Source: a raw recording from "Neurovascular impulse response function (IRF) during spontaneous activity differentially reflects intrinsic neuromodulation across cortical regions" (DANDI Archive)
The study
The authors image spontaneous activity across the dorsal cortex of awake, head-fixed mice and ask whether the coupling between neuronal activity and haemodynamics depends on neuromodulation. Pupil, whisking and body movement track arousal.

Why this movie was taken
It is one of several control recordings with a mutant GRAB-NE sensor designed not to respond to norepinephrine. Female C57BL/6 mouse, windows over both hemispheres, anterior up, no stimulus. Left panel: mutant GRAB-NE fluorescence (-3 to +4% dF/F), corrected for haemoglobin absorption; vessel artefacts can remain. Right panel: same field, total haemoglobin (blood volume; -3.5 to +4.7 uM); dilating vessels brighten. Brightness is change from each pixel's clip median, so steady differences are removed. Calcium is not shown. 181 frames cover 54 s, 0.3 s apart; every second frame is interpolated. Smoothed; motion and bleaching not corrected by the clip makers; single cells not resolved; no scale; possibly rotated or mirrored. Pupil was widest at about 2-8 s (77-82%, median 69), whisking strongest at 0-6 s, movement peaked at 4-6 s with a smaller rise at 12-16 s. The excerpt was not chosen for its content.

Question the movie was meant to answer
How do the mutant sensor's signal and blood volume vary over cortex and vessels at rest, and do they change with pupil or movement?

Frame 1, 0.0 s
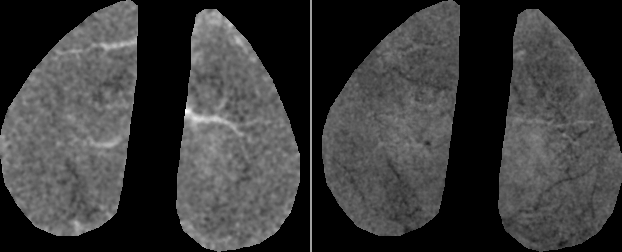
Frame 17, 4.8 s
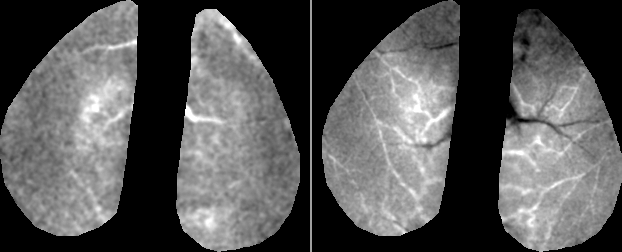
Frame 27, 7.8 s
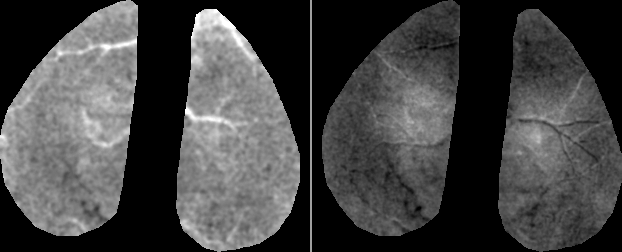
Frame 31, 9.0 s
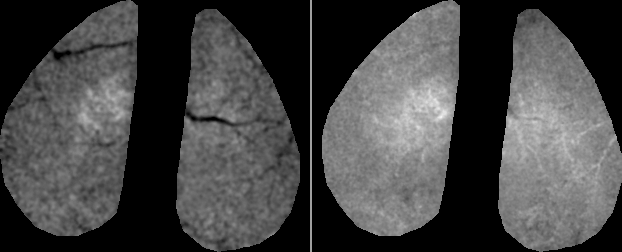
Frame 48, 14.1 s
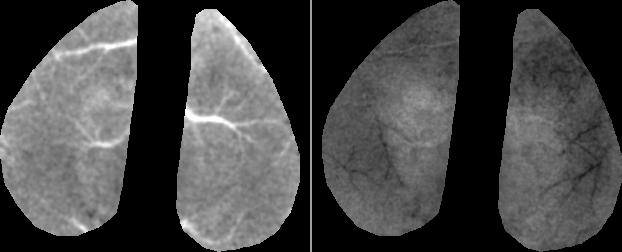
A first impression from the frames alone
Mutant norepinephrine sensor stays raised cortex-wide while the pupil is wide, across opposite blood-volume changes. Frames show mutant GRAB-NE fluorescence rising from about 3 s, staying 1-1.8% high until about 8.4 s, then falling below median by 9.0 s. Total haemoglobin rises and falls several times within that plateau, and frontal and central-medial cortex have opposite blood changes. The notes give r about 0.84 with pupil, mostly from this episode. Established: activity-independent GFP can brighten at locomotion onset, largely through haemodynamic occlusion. Inference: a component set by arousal but not by local total haemoglobin (oxygenation, autofluorescence, pH, axial brain movement, or residual ligand sensitivity) could mimic norepinephrine release with a believable plateau shape and duration. The rapid end between 8.4 and 9.0 s seems abrupt for tissue metabolism and may favour an optical or mechanical source.

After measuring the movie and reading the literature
Norepinephrine-blind sensor still brightens when the pupil widens
A fluorescent sensor altered so that it should not detect norepinephrine still brightened by about 1% over the whole mouse cortex in both clips that held a clear pupil dilation (one per mouse), in tissue where blood volume fell as well as where it rose, for a reason that these movies cannot settle.

The tests that would settle the cause could not be run: raw fluorescence, separate oxy- and deoxyhaemoglobin, axial displacement, and cortex without sensor. What follows establishes the signal, not its source.

The mutant sensor should be blind to norepinephrine, so cortex-wide brightening during arousal matters for controls. It is there. From 3.0 to 8.4 s, 8 of 8 regions rise by 0.7-1.9%, including frontal cortex that lost blood and medial cortex that gained it, and all pixels are positive on average.

A plateau of about 1% appears in 2 of 4 mutant clips, the two with clear dilations, one per mouse; the other two rise by 0.45 and 0.17%. Pupil correlation is positive in 4 of 4, r 0.83, 0.65, 0.82, 0.46, and survives detrending at 0.78, 0.68, 0.75, 0.26. The fourth clip is weak, and mismatched pairs reach 0.63, so only the pooled result is firm.

Two first-reader claims need narrowing. First, the signal is not free of blood volume. Tissue with rising haemoglobin brightens more than tissue with falling haemoglobin in 4 of 4 clips, though both brighten. The slope on haemoglobin flips sign between rim and centre in the same way in both mice, so opposite blood changes partly yield the same sign. Second, it is not specific to pupil. The sensor rose in 14 of 15 bins of pupil rise, many of them consecutive, but also in 6 of 7 strong-movement bins without one. Arousal or movement is the safer description.

Regressing out haemoglobin pixel by pixel leaves 1.08 of 1.32% and, in the second mouse, 1.05 of 1.16%, strongest over large veins. Vein emphasis suggests oxygenation or venous blood under an imperfect correction, which a similar instrument makes with known path lengths. That is inference, and lateral tissue away from veins also brightens. A lateral-shift index explains little; axial movement, autofluorescence, light-source fluctuation and residual ligand sensitivity stay open.

The abrupt end is the largest step in the clip, but pupil falls across the same bins and 0.6 s sampling can alias pulse and breathing. It does not single out an optical source.

For scale, the mutant gives 0.05-0.08% per pupil point; two functional-sensor clips in other mice give 0.126 and 0.056. Large norepinephrine swings exceed the artefact; small ones may not.

The nearest opened paper shows GFP rising about 1% at locomotion onset and widefield GRAB-NE1m resembling GFP. What remains new is a corrected mutant GRAB-NE map still following arousal. The source paper could not be opened and may report this.

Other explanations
1. Movement, axial shift or focus: about 18%. For: movement peaks at 4-6 s; embossed vessels at frame 21; GRAB also rose in 6 of 7 strong-movement bins without a pupil rise above 0.5 point (+0.59, +0.22, +0.38, +0.57, -0.28, +0.04, +0.46%), so the signal is not pupil-specific. In rec_16137718 movement is as good a predictor as pupil (0.10 against 0.08). Against: a lateral-shift index that ranks frame 21 first correlates weakly with GRAB (0.23, 0.16, 0.39, -0.04); pupil outweighs movement in 3 of 4 clips; partial r with pupil, given movement and HbT, is 0.78, 0.55, 0.75, 0.36. Axial shift untested.
2. Residual ligand sensitivity, pH or other fluorophore change: about 13%. For: zero-lag peak with pupil in 4 of 4, wide spread. Against: abrupt end, vein emphasis. Untested directly.
3. Metabolic (flavoprotein) autofluorescence: about 10%. For: green and cortex-wide. Against: abrupt end; another laboratory's no-indicator control was greatly attenuated. Untested here.
4. Excitation-light or stray-light fluctuation: about 5%. For: global. Against: spatial structure. Untested.
5. Bleaching, drift, median subtraction: under 4%. Rises occur at the start of one clip and end of another; detrending keeps the correlation.
6. Chance: under 2% pooled, but single clips are weak: mismatched GRAB-pupil pairs reach r 0.63.

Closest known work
NEAREST, opened: PMC12119086. GFP rises about 1% at locomotion onset (two-photon), widefield GFP is similar in magnitude, and widefield GRAB-NE1m resembles GFP; attributed mainly to haemodynamic occlusion and attenuated without indicator. Same: an inert green signal mimics a norepinephrine sensor. Left as new: a ligand-insensitive GRAB-NE mutant, after the authors' haemoglobin correction, following spontaneous pupil size, with tissue gaining and losing blood both brightening.
PMC10853926 (opened): GRAB-5HT stimulus response matched by GFP; a fall, two-photon, sensory.
PMC11177117 (opened): similar instrument, known path lengths in the correction; no inert-sensor pupil test in the passages read.
PMC10238096 (opened): inert mCherry axons unchanged at whisking or walking; red, two-photon.
PMC9352348 (opened): GRAB-NE coupled to pupil; no mutant-sensor control in the passages read.
PMC5759369 (abstract only): flavoprotein signals corrected for blood flow.

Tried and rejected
- Per-pixel HbT regression, instantaneous or lagged, as full explanation: removes only about a fifth of the main rise.
- Common time course plus pixel-specific HbT slope: pupil r falls to 0.63, 0.55, 0.75, 0.40 but stays positive.
- Lateral displacement: weak.
- Rim-only effect: r 0.77 at rim, 0.84 in centre.
- Slow drift: detrended r 0.78, 0.68, 0.75, 0.26 (linear) and 0.73, 0.74, 0.64, 0.31 (quadratic).
- 'Follows pupil and not movement': rejected; 6 of 7 movement bins without pupil rise also brightened.
- Data handling: per-pixel median subtraction sets zero but cannot create a within-clip rise; interpolated frames were dropped outside; averaging pixels could fake a global signal, but almost all single pixels are positive. The excerpt starts 3 s before the main episode and the second mouse's clip ends inside its own, so baseline is short and its decay is unseen. Sampling every 0.6 s can alias heartbeat and breathing into single-frame steps, which weakens the reading of the 0.6 s fall. The authors' upstream correction could itself have produced the signal; that is the leading explanation.
- A check failed on an import.

